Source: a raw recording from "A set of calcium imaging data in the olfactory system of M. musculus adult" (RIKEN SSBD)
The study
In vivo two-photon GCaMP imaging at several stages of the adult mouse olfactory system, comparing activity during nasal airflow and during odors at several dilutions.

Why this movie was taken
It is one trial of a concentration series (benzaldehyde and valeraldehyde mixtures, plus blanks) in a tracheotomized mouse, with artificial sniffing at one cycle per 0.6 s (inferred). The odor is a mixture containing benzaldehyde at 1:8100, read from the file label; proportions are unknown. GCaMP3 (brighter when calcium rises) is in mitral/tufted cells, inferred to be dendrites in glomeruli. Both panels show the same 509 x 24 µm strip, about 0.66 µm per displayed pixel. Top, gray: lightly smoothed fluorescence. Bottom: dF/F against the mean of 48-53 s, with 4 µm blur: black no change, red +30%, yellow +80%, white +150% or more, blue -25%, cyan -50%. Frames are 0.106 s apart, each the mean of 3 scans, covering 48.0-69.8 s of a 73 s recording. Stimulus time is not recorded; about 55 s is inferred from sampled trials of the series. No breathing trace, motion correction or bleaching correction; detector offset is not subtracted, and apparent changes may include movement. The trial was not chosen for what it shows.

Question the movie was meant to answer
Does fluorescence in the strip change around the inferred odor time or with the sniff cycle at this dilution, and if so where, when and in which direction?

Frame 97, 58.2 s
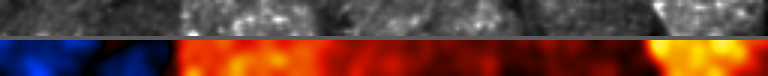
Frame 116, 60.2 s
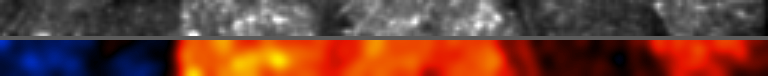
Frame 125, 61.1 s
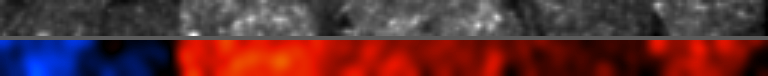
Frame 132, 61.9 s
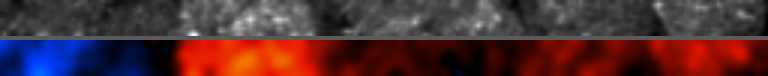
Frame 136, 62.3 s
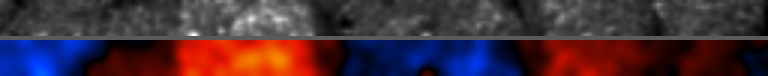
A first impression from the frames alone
Third glomerulus keeps and rebuilds calcium after its odor partner stops, with the strongest spot shifting inside it. Seen: the third territory pulses in step with mid-strip until about 61.4 s. Mid-strip then collapses below baseline, while the third holds near +37% and climbs to about +47% by 63.1 s with little ripple before unloading. In the contact sheets its hottest dF/F spot lies in the right-central part at 58.6-60.2 s. By 62.9-63.1 s the hottest spot is further left, near the middle of the bright arc. Known: lingering GCaMP3 signal alone can only decay, so a climb needs new calcium entry. Inference: a different subset of tufts or dendrites may carry the late phase (self-sustained depolarization, slow receptor input, or release from inhibition when mid-strip shuts off). This would make it a distinct after-response and not a tail.

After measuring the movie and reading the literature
One glomerulus stays active after odor ends
In one mouse, one olfactory glomerulus kept its calcium signal for seconds after the odor seems to end in 3 of 3 benzaldehyde-mixture trials but not in the one valeraldehyde-mixture trial or the one blank, while the claimed movement of its brightest spot did not hold up.

Limits first. At 1:8100 the late climb is 0.171 in one-sniff mean. No control window of that trial exceeds 0.074, but the blank drifts by up to 0.160, so the climb is probable, not secure. The internal map change is no clear step: 0.084 across odor end, against 0.054-0.068 within odor and 0.119-0.162 later, and no excess at 1:300 and only a marginal one at 1:100. There is one trial per condition, in one mouse.

What is solid is persistence. In the weak benzaldehyde trial the third territory and its mid-strip neighbor pulse together until about 61.5 s, the inferred odor end. The neighbor falls below baseline; the third holds at 0.84-0.95 for three sniffs, with a threefold smaller ripple, then decays. Persistence appears in 3 of 3 benzaldehyde trials, with cycle means at 65.6 s of 0.20, 0.92 and 1.08 at 1:8100, 1:300 and 1:100. It is absent in 1 of 1 valeraldehyde trial, although that mixture excites the territory more, and in the blank. At 1:100 there is a plain rebound, from 0.51 to 1.21. Rises beyond all controls are clear in 1 of 3 trials, marginal in 1 and not met in 1.

The hot-spot story mostly fails. The right spot remains as hot as before; the middle spot gains, its ratio to the right going from 0.73-0.90 to 0.84-1.01. The hottest point flickers between spots during odor too, and neighboring light lost at the right edge exaggerates the leftward look. Lateral movement is too small to matter; axial movement cannot be measured in one plane.

Could processing make this? Averaging three scans and a 4 µm blur cannot create seconds of persistence or an odorant difference. Display gamma and the unsubtracted offset alter amplitudes, not their order in time, and plain dF gives the same map change as dF/F. Blur and the single-frame excerpt could make a flickering maximum look like a shift.

The mechanism is untested. Release by mid-strip shut-off is unlikely, since at 1:100 mid-strip is silent for seconds before the rebound and with valeraldehyde it stops without one. I infer lingering or recovering benzaldehyde-type input, perhaps with intrinsic prolonged mitral/tufted activity. The nearest paper opened, PMC8059884, reports prolonged odorant- and glomerulus-specific glutamate after odor offset, and mitral off-responses are published. The likely source (inferred from a citation) could not be read. This is a new case of a known kind.

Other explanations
1) Release when mid-strip shuts off: about 7%. At 1:100 mid is already -0.12 from 58.4 s and does not change as the third jumps; with valeraldehyde mid falls from 1.01 to -0.03 without a rebound in the third. Two single trials against; inhibition from unseen glomeruli is untested.
2) Pure GCaMP3 decay: about 3% for persistence overall. It cannot give the 1:100 jump, and the valeraldehyde trial clears quickly. For the 1:8100 trial alone, slow decay plus a spontaneous fluctuation is not excluded (about 15%).
3) Airflow or valve disturbance at odor end shaping the dip: about 10%, untestable without a trace.
4) Movement or focus: about 5% for persistence, 15-20% for the map. Lateral shift is small. A true axial test cannot be run; as a proxy, structure in second, dim and mid territories keeps r=0.93-0.98 with baseline, no worse after odor than during it.
5) Light spilling from mid-strip into the right edge: real, edge columns fall from 0.95 to 0.70 and the gap from +150% to +19%. It contributes to the leftward look of the map; inner columns still change (split-half r=0.77), but this shows reproducible drift and not a step.
6) A distinct late subset of tufts: about 10%. All inner blocks climb, the right spot stays hot, and the off-step is not clearly beyond drift.
7) Different sniff phase sampled: against, in-odor peaks and troughs give the same weights (middle 1.09/1.10, right 1.30/1.36).

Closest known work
Nearest opened: PMC8059884 (passages), glutamate onto mitral/tufted dendrites, with prolonged increases returning slowly to baseline after odor offset, differing among glomeruli and odorants. Same: odorant- and glomerulus-specific persistence. Differs: glutamate, and no dip and rebuild in the passages read. It cites Matsumoto 2009 (persistent mitral discharge) and Patterson 2013 (odor afterimage), known to me there only as references.
PMC6597857 (passages): mitral/tufted responses outlasting receptor input, and within-glomerulus timing diversity. Differs: single-inhalation timescale.
PMC4219419 (passages): occasional mitral off-responses, none in almost 1000 external tufted cell-odor pairs. Differs: somata.
PMC3578271 (passages): OFF responses in juxtaglomerular neurons. Differs: cell type.
PMC6175855 (passages): a few mitral signals outlast optogenetic drive.
PMC5890244 (passages): temporally diverse sister mitral/tufted cells. Differs: spikes.
PMC7335155 (passage): receptor-neuron antagonism; no offset rebound found.
PMC8127944, PMC8275716, PMC11908152: offset terms searched, nothing relevant.
Left as new: only the particular case, a benzaldehyde-mixture rebound in one glomerulus that a valeraldehyde mixture does not leave; at most a spatial drift within it.

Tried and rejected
Withdrawn: '9 SD' for the climb, since the blank's own rises reach 0.160; a map 'step' at odor end, since equal-gap drift is similar. Rejected: hottest-spot position as evidence of a shift (flickers in odor); mid-strip disinhibition as main cause; lateral movement (a 2 px control shift was recovered as 1.9); sniff-phase sampling; division by F0 as the cause of the map change (plain dF gives the same, 0.087 against 0.084). Not usable: valeraldehyde after-map, because dF/F is near zero or negative. Cannot be run: axial motion, odor timing, airflow, repeat trials, receptor input.

